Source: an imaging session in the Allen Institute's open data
# Inhibition in the visual cortex of a mouse that either runs or works

Near the surface of this mouse's visual cortex lie a few dozen inhibitory cells that go quiet when she runs. When she stops, they do not come straight back. She can sit, watch the screen and earn water for some fifteen seconds before they resume, and once they do they can stay active for minutes. A much larger group of inhibitory cells, most common a little deeper, does the opposite and starts to fall as soon as she stops. Twice in the hour, a partly overlapping group surged within about a second and stayed high for minutes, for no reason that the screen or the wheel reveals.

Inhibition here therefore follows the animal's state on several time scales at once. Through all of it, the same population holds a steady record of the picture on the screen, apparently down to which stripes are light and which are dark.

## The circuit and the experiment

Inhibitory neurons control when and where the excitatory cells of the cortex can fire. From other work, parvalbumin cells mainly inhibit cell bodies, somatostatin cells inhibit dendrites, and VIP cells inhibit other inhibitory cells, especially somatostatin cells. Layer 1, the thin sheet at the surface, has its own inhibitory types among the dendritic tips that receive input from distant areas.

In this six-month-old female, inhibitory cells of all classes were targeted with the calcium indicator jGCaMP8s. Eight planes in primary visual cortex, each 400 µm wide and between 42 and 266 µm deep, were imaged about 11 times a second for an hour. They held 758 cell bodies once likely duplicates were set aside. The top two planes probably lie in layer 1 and the rest in layer 2/3. Activity is given as ΔF/F, the fractional rise in a cell's fluorescence above its baseline. No cell's molecular type is known, so every type named below is a guess.

The mouse was at the first stage of a change-detection task (Garrett et al., 2020, eLife). A stationary grating stayed on the screen, typically for nine seconds, and then turned by a right angle. A lick within a second earned water. The grating changed 320 times among four angles. Twenty-two changes came with free water: the first five, and then one after every ten misses in a row. The mouse was head-fixed and free to run on a wheel.

## The running mouse sees the change but does not answer

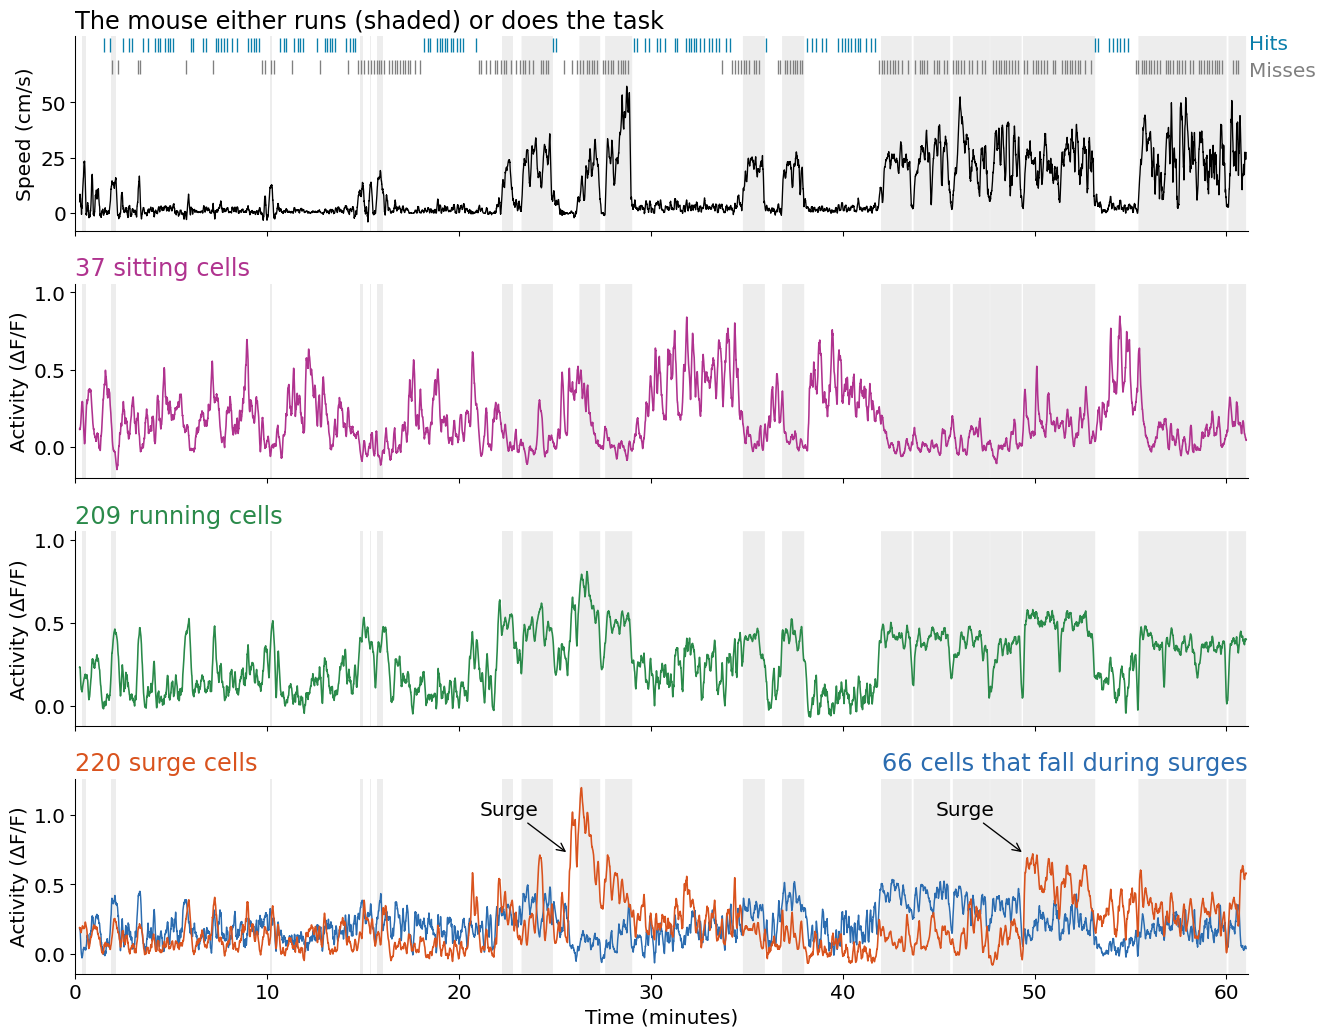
The mouse sat for 52% of the task and ran for 37%, and the two states gave almost separate behaviours. Sitting, she answered 109 of 158 changes (69%), where her spontaneous licking would have scored about 20%. Moving at 5 cm/s or more, she answered 1 of 140. Running took over as the hour went on, but a free drop at 53 minutes brought her back to a string of hits, so she had not simply lost all interest in water.

The missed changes still reached her. During brisk running, a change cut her mean speed from 25 to 14 cm/s within half a second. She slowed by more than a quarter on 77% of those changes, against 19% of comparison moments. The inhibitory cells registered them too. Their mean rise in the first half second was 0.08 on running misses, 0.09 on sitting misses and 0.11 on hits. On running trials their pattern identified the new orientation every time, tested on held-out trials.

The failure therefore probably lies beyond this patch of cortex, in the step from seeing a change to licking for it. It also means that running and disengagement cannot be separated in this session. Any cell described as following one may be following the other.

## Superficial cells that wait for the mouse to settle

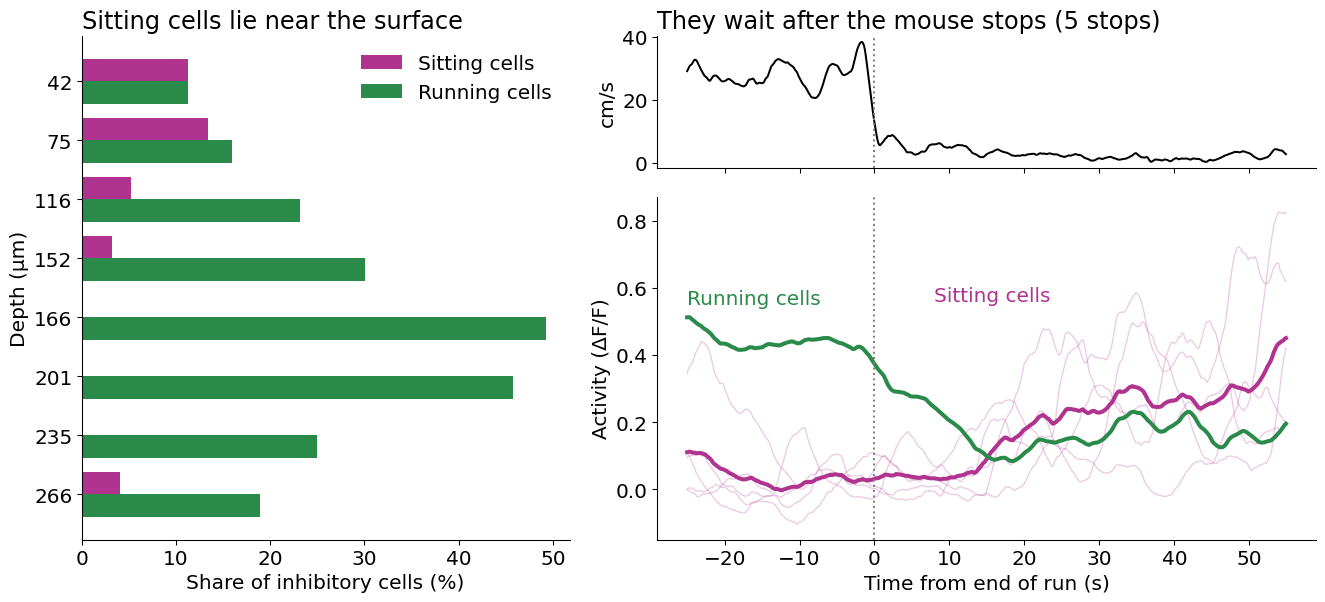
Running raised the activity of 341 cells and lowered that of 80, where chance would give about 19 of each. The strongly affected cells, those shifted by more than half their own standard deviation, comprised 209 "running cells" and 37 "sitting cells".

The two groups lay at different depths. Running cells made up nearly half the population at 166 and 201 µm. Sitting cells made up 12.5% of the top two planes, and 31 of the 37 lay at 116 µm or shallower. Not one appeared among the 288 cells between 166 and 235 µm.

Sitting cells averaged 0.25 at rest and 0.04 during running. They also fluctuated together: at rest, superficial pairs in different planes correlated at 0.53, against 0.20 between a sitting cell and other superficial cells. The preference was stable. Of 49 cells that met the criterion in the first 34 minutes, 46 still favoured sitting afterwards. It did not come from the surrounding mesh of axons and dendrites, the neuropil, which was 2% dimmer during sitting while these cell bodies were 11% brighter.

Their most unusual feature is their delay. Five long runs ended in a lasting stop, each within seconds of a free drop of water. Running cells fell halfway to their resting level in about 2 seconds and reached it in about 13. Sitting cells stayed near their running level for the first 12 seconds on average. They rose halfway in about 16 seconds and took a median of 24 to reach their usual sitting level. They therefore began to rise about when the running cells finished falling. Ten brief pauses to drink more than halved the activity of running cells and lifted sitting cells only from 0.04 to 0.09.

It is tempting to call them engagement cells, but the mouse performed well while they were quiet. She hit all eight changes that came within 25 seconds of a stop, while these cells averaged 0.09. On hits one to four minutes after a stop they averaged 0.46. Nor does movement as such silence them, since 36 of the 37 were excited by the small fidgets of the sitting mouse. Their resting level also changed over the hour, from 0.21 in the first 22 minutes to 0.43 in the rests between later runs.

Other work offers candidates. Most VIP cells in visual cortex prefer running, but a putative layer 1 VIP type and one neurogliaform subtype prefer rest, and such preferences track the acetylcholine receptors that each type expresses (Bugeon et al., 2022, Nature). Cholinergic axons stay active throughout locomotion and quieten slowly afterwards (Reimer et al., 2016, Nature Communications). My guess is that a slowly fading arousal signal holds the sitting cells down, directly or through other inhibitory cells. The delay need not be inside the cells, however. For the first 12 seconds after a stop the mouse kept shuffling at about 5 cm/s and licked at more than twice her usual sitting rate. The cells may be faithfully reporting a slow settling of the whole animal.

## Two surges that running does not explain

At about 26 and 49 minutes, a large part of the population jumped to a new level within roughly a second (first figure, bottom row). Neither jump began at a grating change. The first came during a long bout of contact with the spout while the mouse sat, and kept climbing for some 40 seconds. The second came as she resumed running after a drink. Three similar episodes between 20 and 25 minutes each lasted 15 seconds or less.

The first surge raised 220 cells by more than a standard deviation and lowered 66 by more than half of one, comparing running with running. The "surge cells" were mostly shallow, with a median depth of 116 µm, and included 43% of the top two planes. About a quarter of them were also running cells. The falling cells were deeper, with a median of 201 µm.

The second surge repeated the pattern, with a cell-by-cell correlation of 0.76. The same surge cells rose from 0.10 to 0.56, and the same falling cells dropped from 0.35 to 0.22. Running speed was slightly lower afterwards, 22 against 26 cm/s. A cell's response to running said almost nothing about its response to the surge (correlation −0.12). The first surge faded over three to four minutes, and the second had not fully faded when the recording ended. The two groups also opposed each other during ordinary running (correlation −0.54), though not during sitting.

One clue comes from the final seconds, when the grating was removed. Surge cells rose again, the deeper group fell, and the pattern across cells resembled the second surge (correlation 0.65). The stretch before the first grating resembled it much less (0.25). Yet the mouse had not shut her eyes during the surges. Responses to changes were larger during the second surge than before it, 0.12 against 0.07, and orientation remained readable on 41 of 42 surge trials.

VIP and somatostatin cells are known to inhibit each other, with VIP cells favouring weak contrast and somatostatin cells strong contrast (Millman et al., 2020, eLife). The surges could be that balance tipping towards the VIP side. A burst of arousal could tip it, and so could something that degraded the retinal image, such as a widened pupil or fluid on the eye. No eye measurements were available to decide. A shift of the microscope's focus is unlikely, because removing the grating produced much the same pattern and seven of the eight planes ended within 1.5 µm of where they began. The rise is more certain than the fall, since in the second surge the falling cells dimmed only relative to their brightening surroundings.

## A fidget drives inhibitory cells as strongly as a change

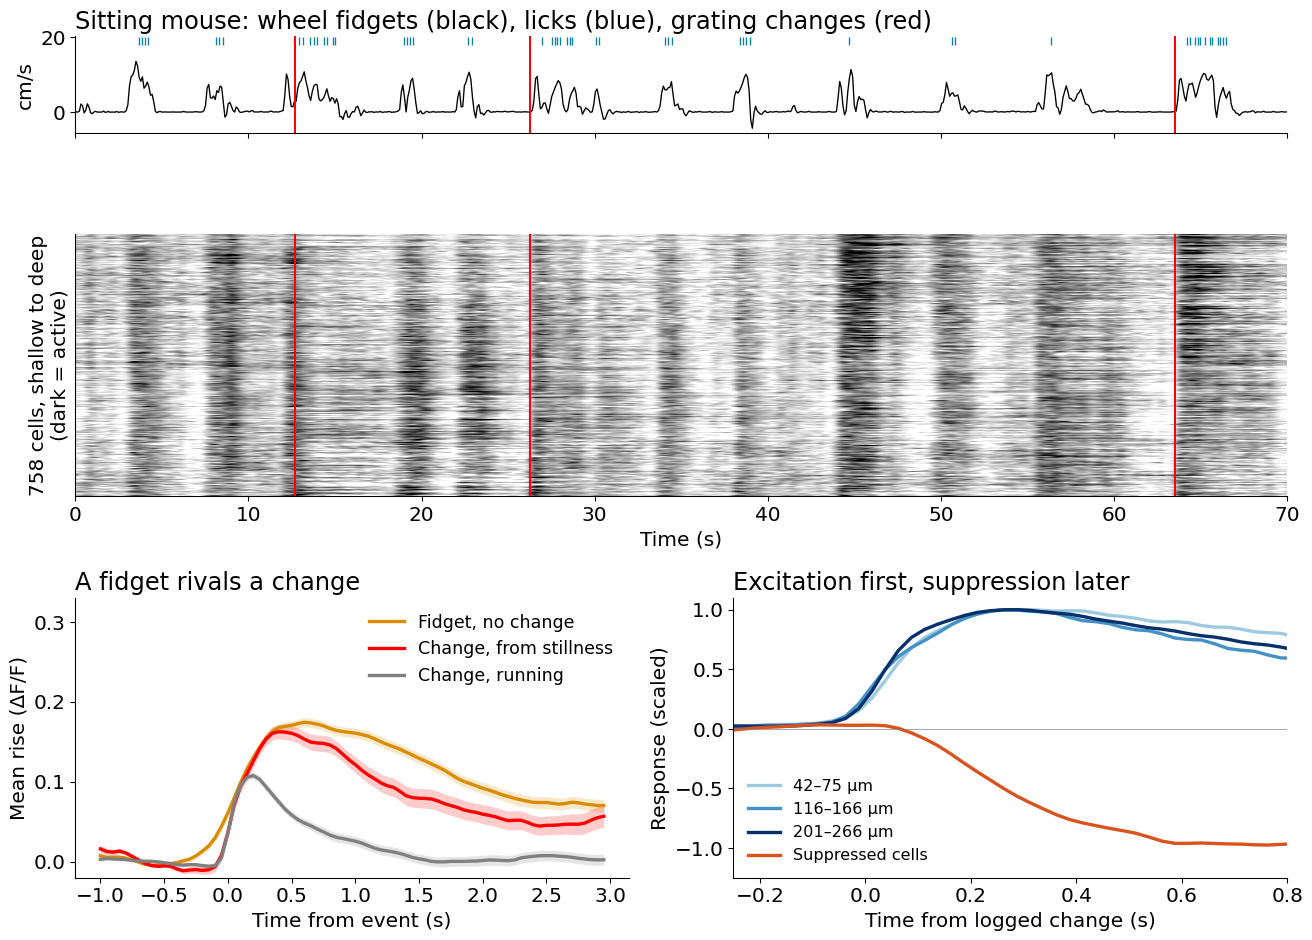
The sitting mouse was rarely still for long. About every 5.5 seconds she nudged the wheel, and 70% of the fidgets that fell between changes included a lick. They look like the impatient guesses of an animal early in training.

These fidgets sent pulses through nearly the whole inhibitory population. Across 183 fidgets with no change on the screen, 711 cells (94%) rose reliably and 18 fell. The mean rise over the first second was 0.16. Fidgets without licks gave 0.13, and random moments gave less than 0.03. Brain movement should brighten some cells and dim others, so it is a poor explanation. Even with the neuropil signal subtracted at full strength, 596 cells still rose. These shared pulses probably explain why pairs of cells were twice as correlated during sitting as during running, 0.22 against 0.10.

A real change from equal stillness gave 0.14. That response is not purely visual, because more than nine in ten such changes were followed by a fidget-sized movement, typically a quarter of a second later. Changes during running, when she braked instead, gave a briefer rise that averaged 0.06.

The two events nevertheless left different patterns. The response to a change doubled from the shallowest planes to the deepest, from 0.10 to 0.20, whereas the fidget response only went from 0.14 to 0.17. Cells that responded strongly to fidgets were largely those that responded to changes from stillness (correlation 0.64), but only weakly those that responded to changes during running (0.24). The pattern across cells correctly identified 93% of held-out changes and 98% of fidgets.

In passively viewing mice, fidgets excited about a quarter of excitatory cells and depressed about a fifth (Ramadan et al., 2022, eNeuro). The movements and criteria differ, but the inhibitory cells here seem far more unanimous. A plausible mechanism is a movement or arousal signal broadcast to all depths, laid over visual input that arrives from below. Eye movements that accompany fidgets may add a visual component.

## Excitation reaches all depths almost together, and suppression follows

A grating change excited 615 cells (81%) and suppressed 46 (6%). With the harshest neuropil subtraction, 466 were still excited. The logged change times and the imaging appear offset by up to about a tenth of a second, so only differences in timing can be trusted.

Among the 448 most reliably excited cells, the middle 80% reached half their peak within a span of 145 ms. Each cell tended to keep its place in that order, which correlated at 0.71 between separate halves of the trials. Depth explained little of the order. Broad shallow, middle and deep groups had median times within 13 ms of each other. The two deepest planes alone led the rest by about 20 ms, a fraction of one imaging frame, but there was no orderly sweep towards the surface. The early and late cells may instead differ in their inputs or in how they handle calcium.

The 23 most clearly suppressed cells reached half their dip about 230 ms after the excited cells reached half their peak. Some of that lag must reflect the slow decay of calcium signals. Their identity is more telling. Of all 46 suppressed cells, 31 were surge cells, although surge cells made up only 29% of the population. Most surge cells, about two thirds, were still excited by a change, but the group rose by only 0.04, against 0.20 for the cells that fell during surges. A new grating thus favours the group that a surge lowers. That fits visually driven cells inhibiting part of a VIP-like group, though no connection was measured.

## The stationary grating leaves a lasting, mapped imprint

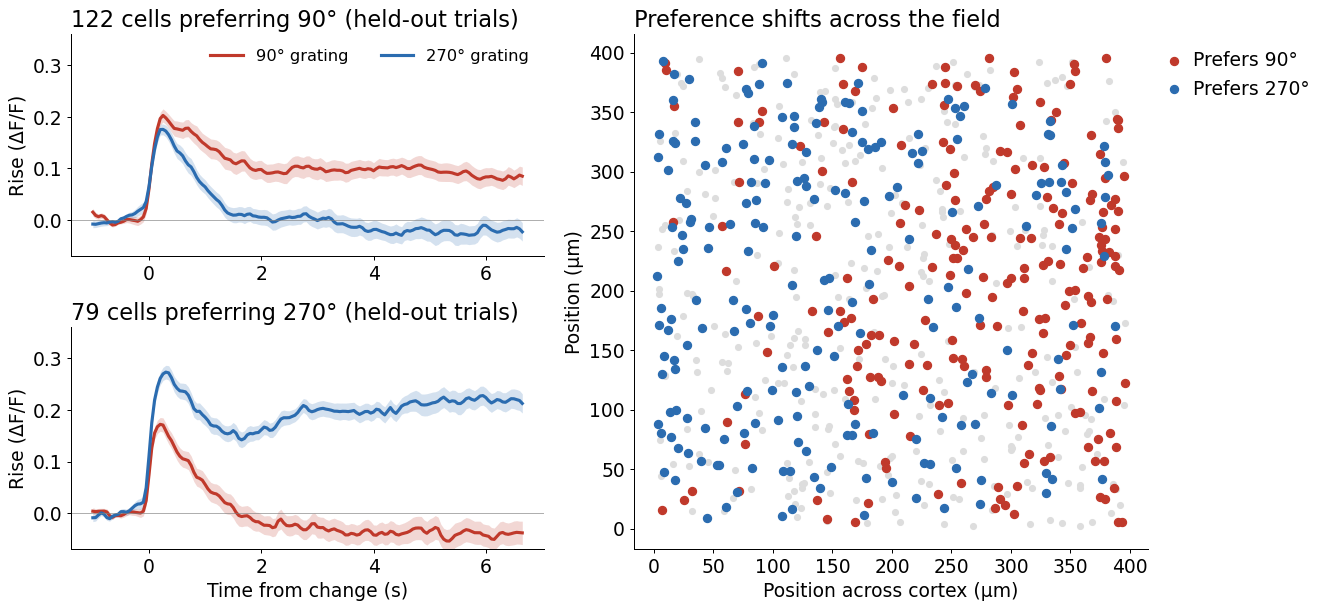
The burst at each change faded within about two seconds, but the information did not. Between 4 and 6.5 seconds later, 501 cells (66%) still differed according to orientation. The population identified it on 318 of 319 held-out presentations, and on 99% of the 83 that lasted long enough to test at 10 to 12 seconds. The preference was lopsided: 427 of the 501 cells were more active with the 90° and 270° gratings, which by the usual convention are horizontal. With no blank screen between gratings, this could equally mean that vertical stripes suppress them.

More surprisingly, 441 cells (58%) distinguished 90° from 270°. These two gratings have the same orientation and should differ only in where the light and dark stripes fall. The traces in the figure follow a subset of these cells. On average they responded to either grating with an initial burst, then held a plateau only for their preferred one. The population told the two apart on all 159 held-out presentations, against 38 to 58% with shuffled labels.

This preference was laid out across the cortex. In one outer third of the field, 17% of the selective cells preferred 90°. In the middle third 54% did, and in the far third 75%. Position explained 14% of the variation among cells, against under 3% with shuffled positions. The neuropil showed the same gradient more cleanly, but subtracting it fully still left 10%. The gradient was strongest between 75 and 201 µm and absent in the deepest plane.

The likely explanation is the cortical map of visual space. The protocol's stripes are broad, so one side of the field may look at a light stripe while the other looks at a dark one. Local inhibition would then carry a coarse, standing copy of the image.

The other pair, 0° and 180°, was distinguished by only 226 cells, was read out on 89% of presentations, and produced hardly any gradient among cell bodies. Head-fixed mice make their rapid eye movements mainly sideways (Zahler et al., 2021, eLife). Such movements would shift vertical stripes across the retina and leave horizontal ones in place. That would explain the asymmetry, but it remains a guess.

## Almost no cell is left out

Ninety-seven cells (13%) had no average response to a change, and they were commoner in the top two planes (20%) than in the deepest three (9%). Most were not blind: 86 of them carried lasting information about which grating was present. Only 1 to 2% of cells showed no visual effect of any kind, or 6% with the harshest neuropil subtraction, and fidgets affected nearly all of those. Cells too dim to be detected would be missing from this count.

Broad participation did not mean large responses every time. A typical change lifted 17% of cells clearly beyond their own background fluctuations, where chance gives 5%. The most responsive tenth of the cells supplied 34% of the summed rise. Large calcium events, exceeding four times a cell's imaging noise, occurred about once a minute in the median cell, measured about 0.9 ΔF/F and lasted about 2 seconds. They are probably bouts of faster firing in cells that are seldom silent, as expected of neurons that pool many inputs.

In this one mouse on one day, then, a change on the screen was only one of several things moving the inhibitory cells, and not the largest. Which of them were active depended on whether she was running, how long ago she had stopped, whether she had just fidgeted, and on a slower state that the wheel did not show. Whether the fidget pulses and the waiting cells persist once she learns to hold still is a question for later sessions.

